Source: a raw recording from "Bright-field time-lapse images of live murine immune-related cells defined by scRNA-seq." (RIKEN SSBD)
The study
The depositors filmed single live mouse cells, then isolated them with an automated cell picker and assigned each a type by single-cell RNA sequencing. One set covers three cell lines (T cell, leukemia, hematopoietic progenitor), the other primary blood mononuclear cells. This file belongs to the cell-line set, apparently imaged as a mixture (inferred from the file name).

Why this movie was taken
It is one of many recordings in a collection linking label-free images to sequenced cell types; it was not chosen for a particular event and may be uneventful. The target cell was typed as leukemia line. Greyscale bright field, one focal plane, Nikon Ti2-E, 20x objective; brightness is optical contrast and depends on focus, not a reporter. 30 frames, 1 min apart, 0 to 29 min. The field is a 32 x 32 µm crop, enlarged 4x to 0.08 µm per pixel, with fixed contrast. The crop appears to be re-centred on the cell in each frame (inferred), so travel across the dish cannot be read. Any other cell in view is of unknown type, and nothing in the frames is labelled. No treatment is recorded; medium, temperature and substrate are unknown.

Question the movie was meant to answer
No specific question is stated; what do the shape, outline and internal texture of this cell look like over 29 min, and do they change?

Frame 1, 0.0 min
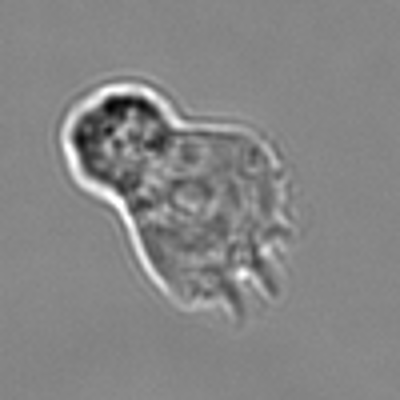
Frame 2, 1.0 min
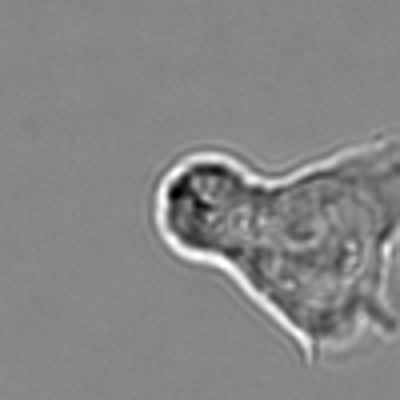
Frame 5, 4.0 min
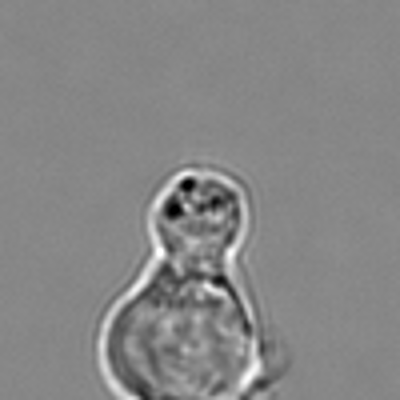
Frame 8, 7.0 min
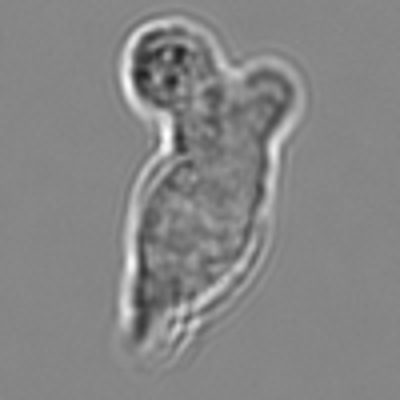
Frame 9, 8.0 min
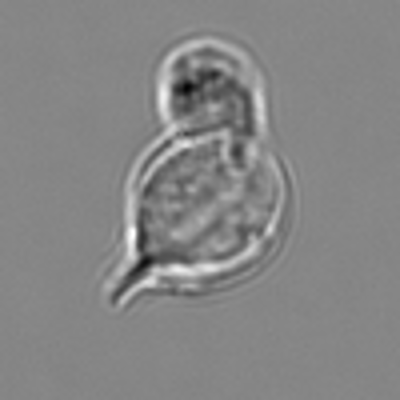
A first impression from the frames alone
The granule pole survives loss and rebuilding of the knob. Seen: dark granules cap one end while there is a neck (0-14 min). They still crowd one end after the neck vanishes (17-25 min), and the knob at 27 min re-forms at that same end. Known: leukocyte uropods gather organelles behind the nucleus. Inference: organelle polarity is held by something other than the constricted shape, perhaps a centrosome or microtubule anchor or a stable cortical domain. This makes the geometry of the neck a result of polarity, or independent of it, rather than its cause. Texture at 17 min is the weakest link, because focus is poor there.

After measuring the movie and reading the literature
Leukemia cell's grainy end outlasts its knob
In one film of one crawling mouse leukemia cell, dark granules stay crowded, though less tightly, toward one end for about ten minutes after the knob there melts into the body, and a knob then forms at what appears to be, but cannot be proved to be, the same end.

The key test could not be passed. To say that a knob returns at the same granule-rich end, one would follow granules from the old knob to the new one. Over one minute the pole matches itself hardly better than it matches unrelated cells, while a quiet cell matches at 0.95-0.98. 'Same end' is therefore an inference from outline and orientation, in 1 event of 1 cell; none of the five other movies repeats it.

The shape change is well supported. A waist is measured in 15 of the first 17 frames, in none of frames 18-27 (17-26 min), and in all of frames 28-30. Frames 21-25 show a single smooth outline, against a hidden neck or a second cell.

The granule bias outlasts the neck in direction more clearly than in strength. With no mark for the pole and at native sampling, the richer end of the long axis is the knob side in 9-10 of 10 neckless frames. With the pole marked by eye, its fifth is richest in 9 of 10, with median enrichment of 1.71 against 2.39 before and 2.61 after. Against this, only 3 of 10 neckless frames clearly exceed what round cells can show by chance, and frames 20-21 do not. Frame 20 has a richer far end, and one search misplaces the pole there. A brief dispersal at 18-20 min remains possible.

My reading is that the uropod swells and narrows again in a cell that stays polarised. Ruffles and spikes lie mostly opposite the granules, judged by eye. Another leukemia-line cell carries a granule-packed knob with trailing fibres in a movie seen in full, but never loses it. The remaining four cells are round and uninformative.

The first reader's causal step is untested. The cell loses a neck, not its front-rear axis. Granules might be held by a centrosome or cortex, or merely remain because ten minutes is short. Nothing shows that polarity causes the neck.

Enlargement did not create the bias, but cropping cuts the body in several frames, re-centring hides travel, and a single focal plane leaves tilt open.

No source paper was found. The nearest known result is spherical CLL cells with polarised surface markers. Rear markers clustered without a stable uropod and endo-lysosomes at uropods are also known. What remains is a single time sequence of knob loss and return, a modest case of a known principle.

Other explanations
Rivals 1 and 2 are mechanisms within the best explanation; the others compete with it.

1. Passive retention: the nucleus and clear front exclude granules, and 10 min is short for them to spread (inference; nucleus not seen). For: the bias weakens at 18-20 min. Against: pole texture changes every minute, although rotation and focus could do that. About 50%.
2. Active hold by centrosome, microtubules or cortical domain (the first reader's inference). For: a precedent for rear markers without a stable uropod. Against: nothing here tests it. About 35%.
3. Neck hidden by tilt or overlap. For: the body is folded and partly out of focus around f16-20. Against: f21-25 show a smooth unnecked outline. About 10% for the whole interval, more for f18-20 alone.
4. Granules disperse and re-gather at a new end at 18-20 min. For: bias near round-cell level in f20-21, granules untrackable. Against: the richer side stays on the left. About 15%.
5. Separate cell. Against: continuous outline with no internal boundary in f21-25. About 3%.
6. Rim, folding or focus creates the bias. For: the same kind of score picks a side in round cells. Against: discrete dots, a steady side, and survival of 10-18 px edge erosion. About 7%.

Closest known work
Nearest: PMC7010256 (opened in passages), human CLL cells. In untreated cultures 12.8% and 5.2% of cells were spherical with polarised CD50/CXCR4. Same: rear identity without polarised shape. Differs: surface markers, fixed snapshots, no neck. What is left as new: a time sequence of knob loss, retained granule bias and knob return in one label-free cell.

PMC2808253 (opened): nocodazole-treated T cells keep ICAM-3 in one patch (about 80% of cells) without a stable uropod. Same: rear identity separable from uropod shape. Differs: drug, membrane markers.

PMC13503823 (opened): endo-lysosomes accumulate at the uropod of mouse CD8 T cells; CCL19-filled vesicles keep position up to five minutes. Differs: labelled, no knob loss in the passages read.

PMC8184920 (opened): lysosomes at the rear of dendritic cells, perinuclear when non-polarised. This fits a cell that has stayed polarised.

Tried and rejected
- Local-minimum spot count: failed on the visible knob, so insensitive; its adverse results are listed in the details.
- Pole-third score around an argmax: also A>B in 26-27 of 30 frames in three round cells, so not evidence alone.
- Granule tracking by template matching: null level, could not follow the pole.
- A check's pole was marked by eye, so its ranks are descriptive. Checks are the checks without a pole mark.
- Neck ratio is unreliable in folded frames (f16-20).

Raw-data processing: the 4x bicubic enlargement cannot make the bias, since it is found again at native 100 px sampling. No frames were averaged or dropped. Cropping cuts off part of the body in several necked frames (such as f3, f7, f14), which can distort far-end values and the f1-17 ratios. Re-centring removes travel. One focal plane and 1-min sampling leave tilt and fast rearrangement open at 16-20 min.

Not run: organelle or nuclear labels, microtubule or myosin inhibition, faster sampling (no such data). Only five other movies could be opened; two T-cell files were left.

